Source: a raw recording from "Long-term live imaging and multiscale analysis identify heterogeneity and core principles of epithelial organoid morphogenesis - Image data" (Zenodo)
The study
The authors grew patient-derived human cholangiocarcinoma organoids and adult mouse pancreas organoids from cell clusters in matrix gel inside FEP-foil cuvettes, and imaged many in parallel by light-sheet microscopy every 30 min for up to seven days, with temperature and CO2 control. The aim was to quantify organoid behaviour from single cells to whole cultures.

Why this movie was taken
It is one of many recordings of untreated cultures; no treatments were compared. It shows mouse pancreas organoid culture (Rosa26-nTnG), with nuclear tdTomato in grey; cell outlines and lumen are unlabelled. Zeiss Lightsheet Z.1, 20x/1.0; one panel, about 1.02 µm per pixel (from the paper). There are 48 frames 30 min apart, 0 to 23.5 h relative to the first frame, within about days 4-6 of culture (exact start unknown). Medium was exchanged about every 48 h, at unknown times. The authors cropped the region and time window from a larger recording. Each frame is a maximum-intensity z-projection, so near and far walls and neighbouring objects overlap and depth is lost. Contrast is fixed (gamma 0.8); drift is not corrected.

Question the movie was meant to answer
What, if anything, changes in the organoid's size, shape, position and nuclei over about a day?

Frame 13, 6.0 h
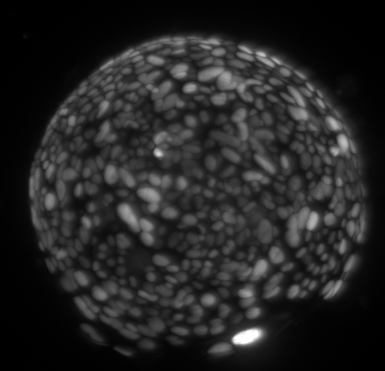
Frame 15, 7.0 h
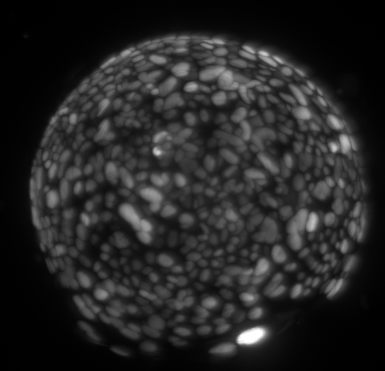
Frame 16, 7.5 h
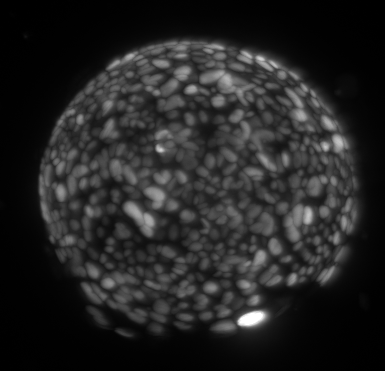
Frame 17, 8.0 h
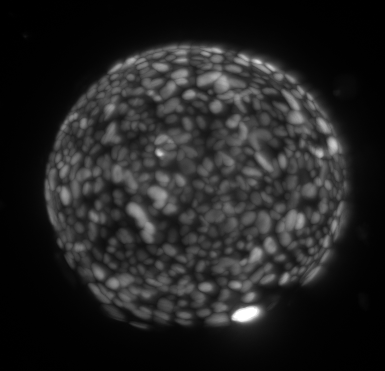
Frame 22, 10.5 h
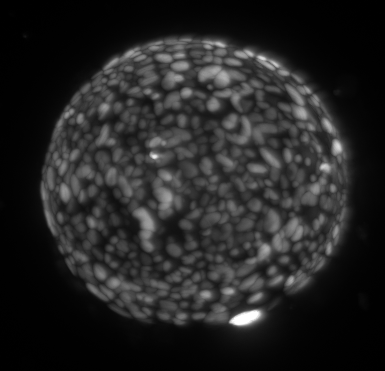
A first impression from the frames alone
A lower cap bounded by two nucleus-poor grooves vanishes on deflation and seems to return at the same places on refilling. Seen: around 6-7 h (frames 13-15) the lower outline is interrupted on both sides, by the known gap on the right and by a looser, stepped stretch with separated flat nuclei on the left. At 8-12 h both flatten into a nearly smooth contour. From about 18 h the gap reopens, and by 22.5-23.5 h the left step is clear again. The notes treated the left step as a late novelty; the whole movie suggests shape memory that depends on inflation. Inference: the grooves could be two cuts through one compliant or constricting belt, made by a ring of thin cells, a basement-membrane difference or a gel constraint, so that the cap behaves as a separate mechanical compartment. Whether the left groove is at exactly the same cells is uncertain in projection.

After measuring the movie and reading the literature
One of two organoid notches reopens after collapse
In one mouse pancreas organoid that lost about a tenth of its width within an hour and then slowly refilled, one of two edge notches smoothed out and reopened between what are probably, but not certainly, the same nuclei, while the sides of the other notch stayed drawn together, so a shared belt that remembers its shape is not supported.

The tests that would decide this cannot be run here: there is no z-stack, no membrane or matrix label and no second cycle. What follows is one organoid and one deflation, in projection.

The organoid swells for seven hours, loses about 10% of its diameter within an hour, and refills almost to its old size. Such collapse and re-expansion is already in the source paper. The first reader proposed that two grooves beside the lower cap vanish and return together, as two cuts through one belt.

One of the two does. The lower-left notch is 13.5 px deep at 7 h, 2.5-7 px from 8 to 16.5 h and 16.5 px at the end. Tracks run forwards and backwards meet on the same nuclei. But the lower of them, D, is uncertain across the collapse: a small template finds one clear match, while larger templates and the reverse match are ambiguous. So 'the same cells' is probable, not shown.

The shape is not restored. Several ledges before collapse become mainly one gap. From the upper nucleus, the boundary is 18 px at 7 h, 14 at 8 h and 43 at the end, more than any of 67 other rim pairs; from its neighbour the change is 25, 18, 31, and from an inner nucleus it is unremarkable. During the first swelling these nuclei approached each other, 25 to 16 px, which is not what a boundary opening simply with inflation would do.

The right gap does not fit the claim. It was still about 20 px deep at 10.5 h, and its brief closure at 12-14 h depends on threshold. Its outline deepens again to 24-27 px, but the flanks go from 81 px at 7 h to 48 at 10.5 h and 41 at the end. A third notch, left of the bright nucleus, also shallows and re-deepens. Three interruptions with different histories speak against one belt, though a ring cannot be tested in projection.

Lopsided refilling fits better: the bottom edge stays still while top and left move out 25 px. That the lower pole is held from outside is inference. Maximum projection, with slow sideways drift of lower rim nuclei, could also produce much of this.

None of three other movies repeats the cycle; in mPO_11 one rim gap keeps its flanking nuclei but recovers only to 0.73. The nearest mechanistic parallel I opened is strain recurring at fixed sites in Hydra.

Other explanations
(1) One compliant or contractile belt, cap as separate compartment, about 7%. For: D, E, F and other cap nuclei fall 12-14 px away from the affine fit at 7.5→8 h, and 154 of 174 matched peaks fit it; notches on both sides and at 80-105° shallow together at collapse. Against: the right flanks do not re-separate while the left ones do; time courses differ. A ring cannot be tested in a projection.
(2) Local weak boundary that opens with size, without anchoring, about 15%. For: left-sector depth rises with size (Spearman 0.95 before, 0.60 after). Against: bordering nuclei approach during the first swelling, and spacing at equal size differs before and after.
(3) Projection or slow turning: walls at different depths produce the ledges and the gap, about 15%. For: maximum projection, inner nuclei behind the gap, lower rim nuclei drift sideways up to 25 px, inner-D unremarkable. Against: stage fixed, late gap dark to background.
(4) Different nuclei border the notch before and after (D or C mis-tracked), about 8%. For: ambiguous matches in a check. Against: backward and forward tracks meet and order C-D-E-F looks kept by eye.
(5) Fixed light-sheet shadow or drift: unlikely; the step moves with nuclei, debris does not move.

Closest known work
PMC7903752 (opened in passages), the nearest: same organoids, same collapse and refill. Left as new: only a cell-level description of one notch closing and reopening, in one organoid.
PMC11925399 (opened in passages): in regenerating Hydra, stretch and rupture recur at actin foci during inflation cycles. Differs: Hydra, actin fibres, rupture holes seen, many samples; here nuclei only, one cycle, no hole seen.
PMC12807866 (opened in passages): in pancreatic organoids, leak and lumen pressure set lumen shape; induced collapse; no rim-notch return in the passages read.
PMC8664257 (not opened, abstract only): Hydra inflation-deflation stretch and Wnt.
Tallapragada et al. 2021, inflation-collapse in intestinal organoids: seen only in a reference list.

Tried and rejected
On the check I ran the missing rank test and a wide-search identity test. The rank test supports an unusual opening only for the upper nucleus and weakly for the mid one; the identity test left D ambiguous. Corrected from the first version: C moves about 45 px, not 35; right narrowing is mostly before 10.5 h, not steady and not simultaneous with left opening; the rim is quiet only at 160-380°, since a third notch exists at 80-105°. Thresholds 20, 25, 35: left result holds, right 'closure' does not. Stage drift rejected. Purely affine deformation fails at the cap. Faint haze below the old cap position from about 9.5 h was seen, not identified. Literature searches for a repeated weak site or gel anchoring in epithelial cysts gave no direct match.

